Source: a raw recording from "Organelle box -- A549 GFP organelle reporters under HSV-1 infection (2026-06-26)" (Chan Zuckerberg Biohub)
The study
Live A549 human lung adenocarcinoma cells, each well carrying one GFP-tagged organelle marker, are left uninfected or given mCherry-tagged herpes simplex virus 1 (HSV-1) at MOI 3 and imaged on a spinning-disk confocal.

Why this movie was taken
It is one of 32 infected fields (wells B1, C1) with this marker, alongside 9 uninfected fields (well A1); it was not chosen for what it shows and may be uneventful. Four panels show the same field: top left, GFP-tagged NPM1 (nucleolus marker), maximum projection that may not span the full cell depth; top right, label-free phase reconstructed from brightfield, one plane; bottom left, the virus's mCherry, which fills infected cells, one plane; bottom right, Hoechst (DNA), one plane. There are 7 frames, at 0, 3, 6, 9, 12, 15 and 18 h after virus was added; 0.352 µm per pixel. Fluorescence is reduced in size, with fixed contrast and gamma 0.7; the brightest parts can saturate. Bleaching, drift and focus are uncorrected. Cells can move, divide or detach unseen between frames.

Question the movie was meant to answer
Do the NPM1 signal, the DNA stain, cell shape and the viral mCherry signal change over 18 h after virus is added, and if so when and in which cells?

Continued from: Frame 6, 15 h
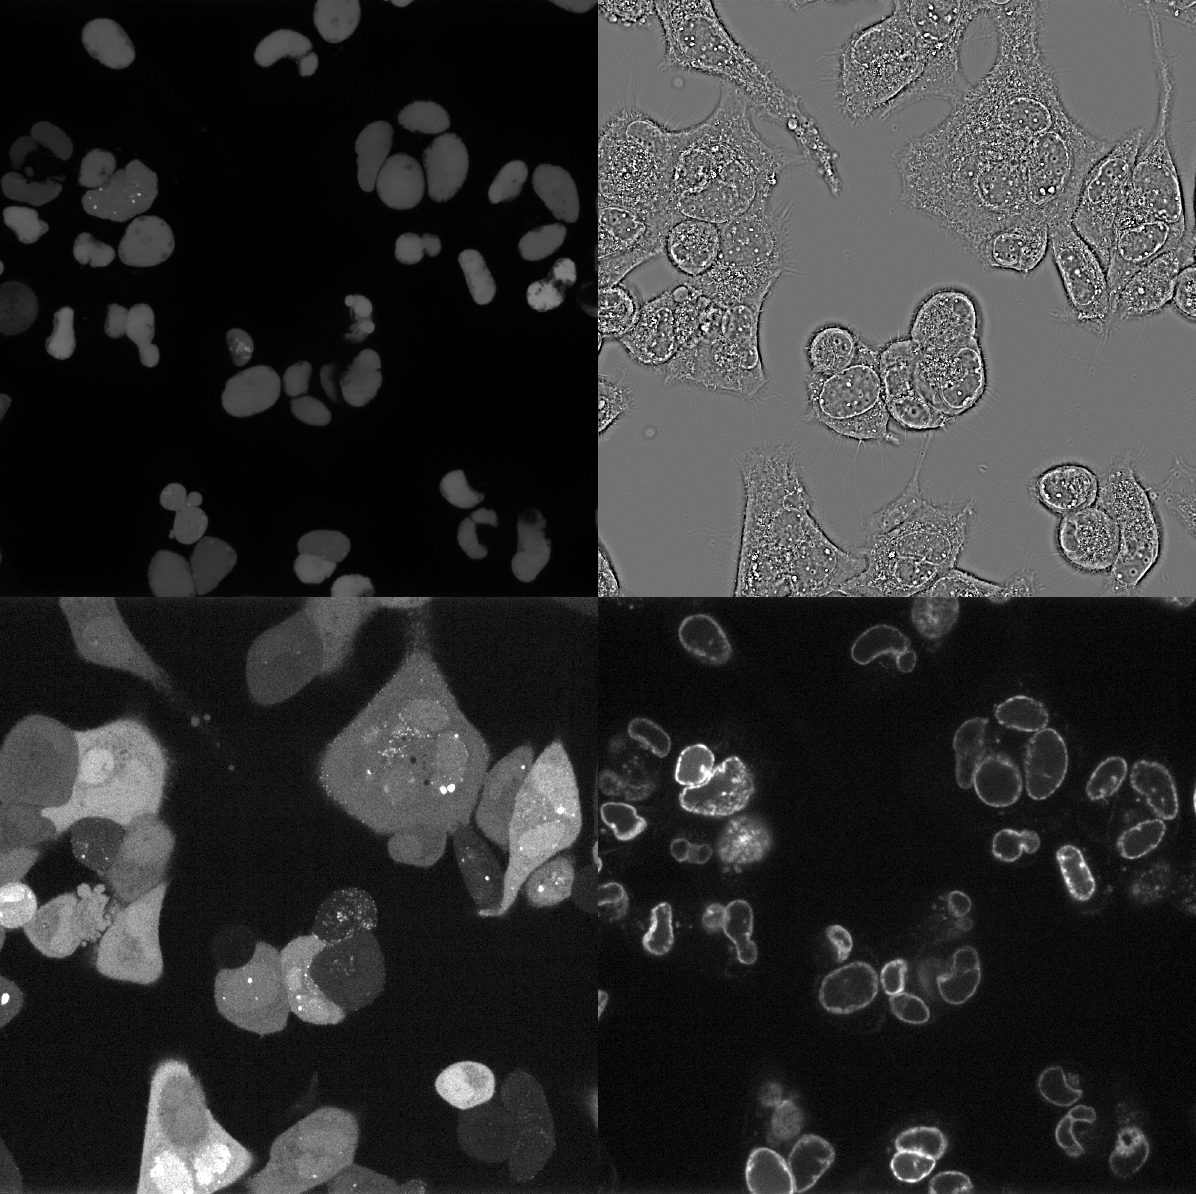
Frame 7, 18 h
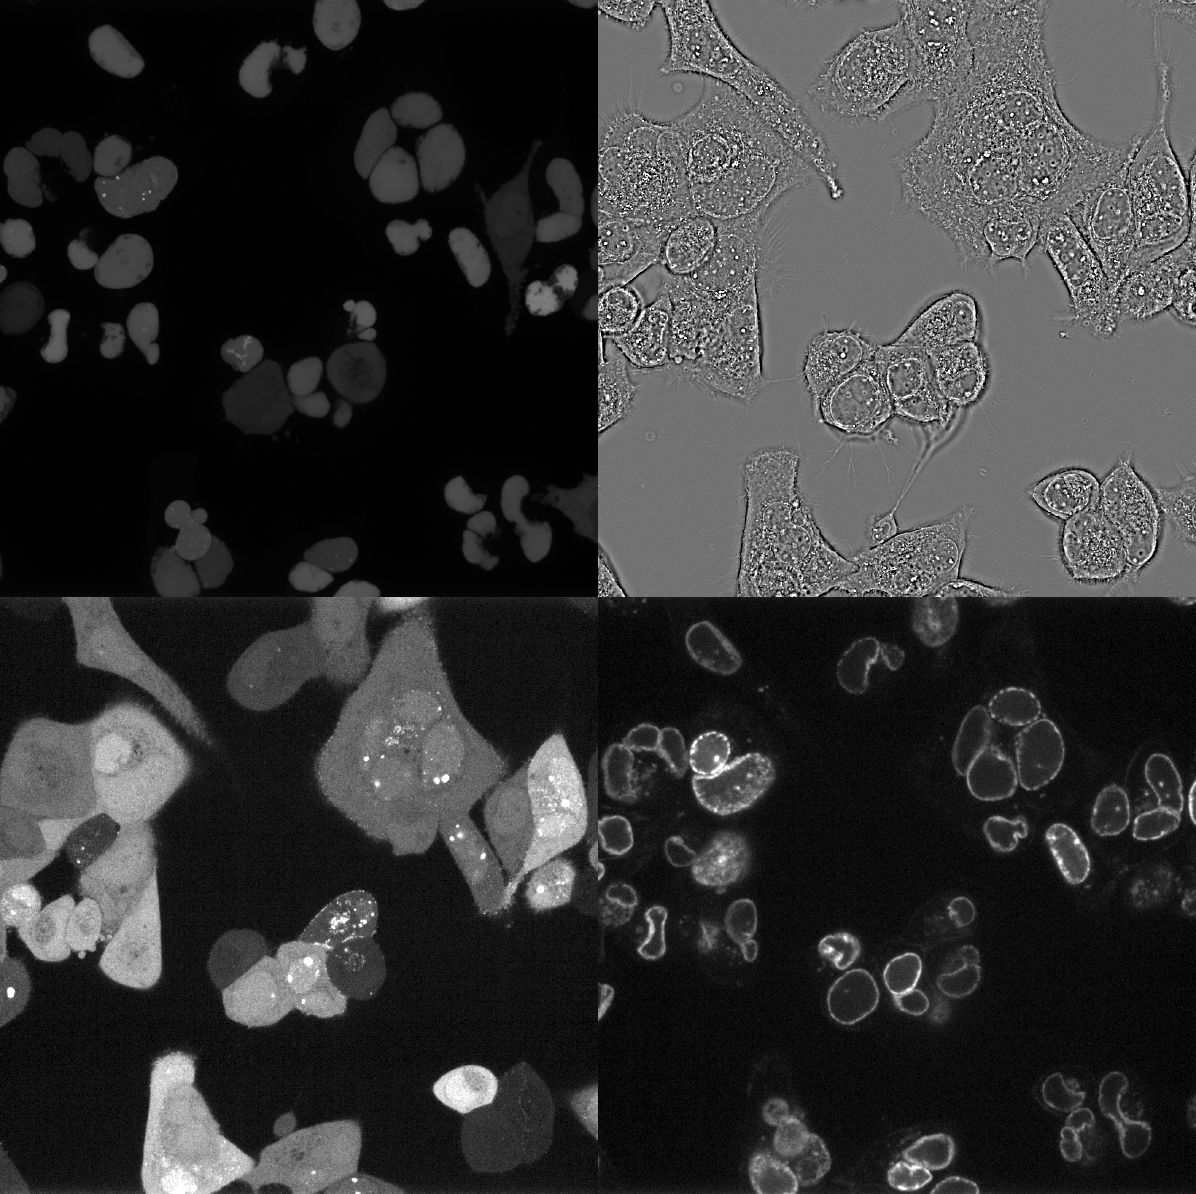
Loss of NPM1 from nuclei has spread from the left-edge cell at 15 h to several more. In the lower-left cell of the central cluster and the spindle cell beside the upper group, NPM1 has dimmed about threefold over the nucleus and now outlines the whole cell, while Hoechst still shows a nuclear rim. The cluster's right-hand cell changes similarly. The persistent DNA rim argues against mitosis; the envelope has probably become leaky, as HSV-1 can do in other cells by dilating nuclear pores and impairing the envelope (PMC6584977), although altered transport is possible. Leakage does not track mCherry level: the right-hand cell stays weakly positive.

Cytoplasmic mCherry foci have coarsened in the cluster's upper cell, which has re-spread, suggesting merging vesicles or growing aggregates; foci inside nuclei persist elsewhere. The small cell below the upper group has lost its mCherry boundary, consistent with local fusion, though overlap could mimic it. The oval of the lobed-nucleus cell at bottom left has climbed to roughly three quarters of its host's mCherry since 12 h, through its own expression, mixing or overlap.

The small central nucleus keeps NPM1 strands as its cell's mCherry rises. The blebbing cell has largely lost its blebs and remains mCherry-filled, so blebbing was not immediately lethal.

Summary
HSV-1 delivers its genome to the nucleus, turns on viral genes there and reorganises the host nucleus. At 0 h the A549 cells formed a nearly continuous sheet, and many concentrated NPM1 in coarse nucleoli. By 3 h cells had retracted and some nucleoli had broken into beads, with little or no detectable mCherry. At 6 h about ten cells expressed mCherry, and nuclei in the two brightest and in one faint cell had DNA rims around dark interiors, consistent with replication compartments displacing chromatin. Expression spread widely by 9 h and nearly culture-wide by 12 h, as NPM1 dispersed through most nuclei, a redistribution that HSV-1 UL24 is known to drive (PMC3019417). Slower cells probably started later or received fewer active genomes. mCherry bodies formed inside nuclei from 9 h and puncta gathered in the cytoplasm of some cells; one cell blebbed from 12 h. NPM1 filled one whole cell at 15 h and several by 18 h despite persisting DNA rims, suggesting loss of nuclear containment. Contraction was partly reversible, and most visible cells remained attached and mCherry-filled at the end.

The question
Yes, all four readouts change. Cell shape changes from 3 h: cell-free area rises from about 8% at 0 h to 42% at 9 h, then eases to 37%. NPM1 beads in some cells at 3 h and is dispersed in most by 12 h; median nuclear NPM1 roughly halves by 18 h, against a 15–20% fall in three uninfected fields. Hoechst rims appear in about 15 of 37 measured nuclei at 6 h and 24 of 32 at 15 h, against at most four per frame in two uninfected fields. mCherry is clear over about 9 of 45 nuclei at 6 h, half at 9 h and nearly all at 12 h. The 0, 6, 9 and 18 h frames show the progression best. Early cells include two large left-hand cells; a cell right of centre lags until 15 h, and a small central nucleus keeps NPM1 strands at 18 h. The uninfected fields close their gaps, keep coarse nucleoli and stay mCherry-negative, so even the early retraction and beading probably belong to infection, although wells differ and no single early cell can be proved infected. Three-hour gaps and movement prevent exact ordering in many cells.

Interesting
First, NPM1 fills a few whole cells at 15–18 h despite intact-looking DNA rims, without tracking mCherry. This could mean a leaky envelope or altered transport; I am confident of the redistribution, not its cause. Imaging lamin and an inert nuclear reporter every few minutes would separate them.

Second, mCherry foci are of two kinds. Large ones lie inside DNA rims, in the central cell from 9 h and the upper group from 12 h; fine, clustered ones lie in the cytoplasm of the upper group and the central cluster's upper cell. The nuclear bodies could be replication compartments or aggregated viral protein; some fluorescent tags on the capsid protein VP26 aggregate in the nucleus (PMC3432071), but which protein is tagged here is not stated. The cytoplasmic puncta could be Golgi-derived, endosomal or autophagic. Confidence is high for location and low for identity; capsid, replication-protein and organelle markers would test this.

Third, several DNA rims look beaded at 18 h, including in the upper group and a nearby elongated nucleus, slightly more than at 9–15 h. In other work compacted chromatin develops gaps that let capsids reach the envelope (PMC5378911). Confidence is low because Hoechst is one plane, the increase is small and another infected field shows none; three-dimensional super-resolution of DNA, lamin and capsids would test it.

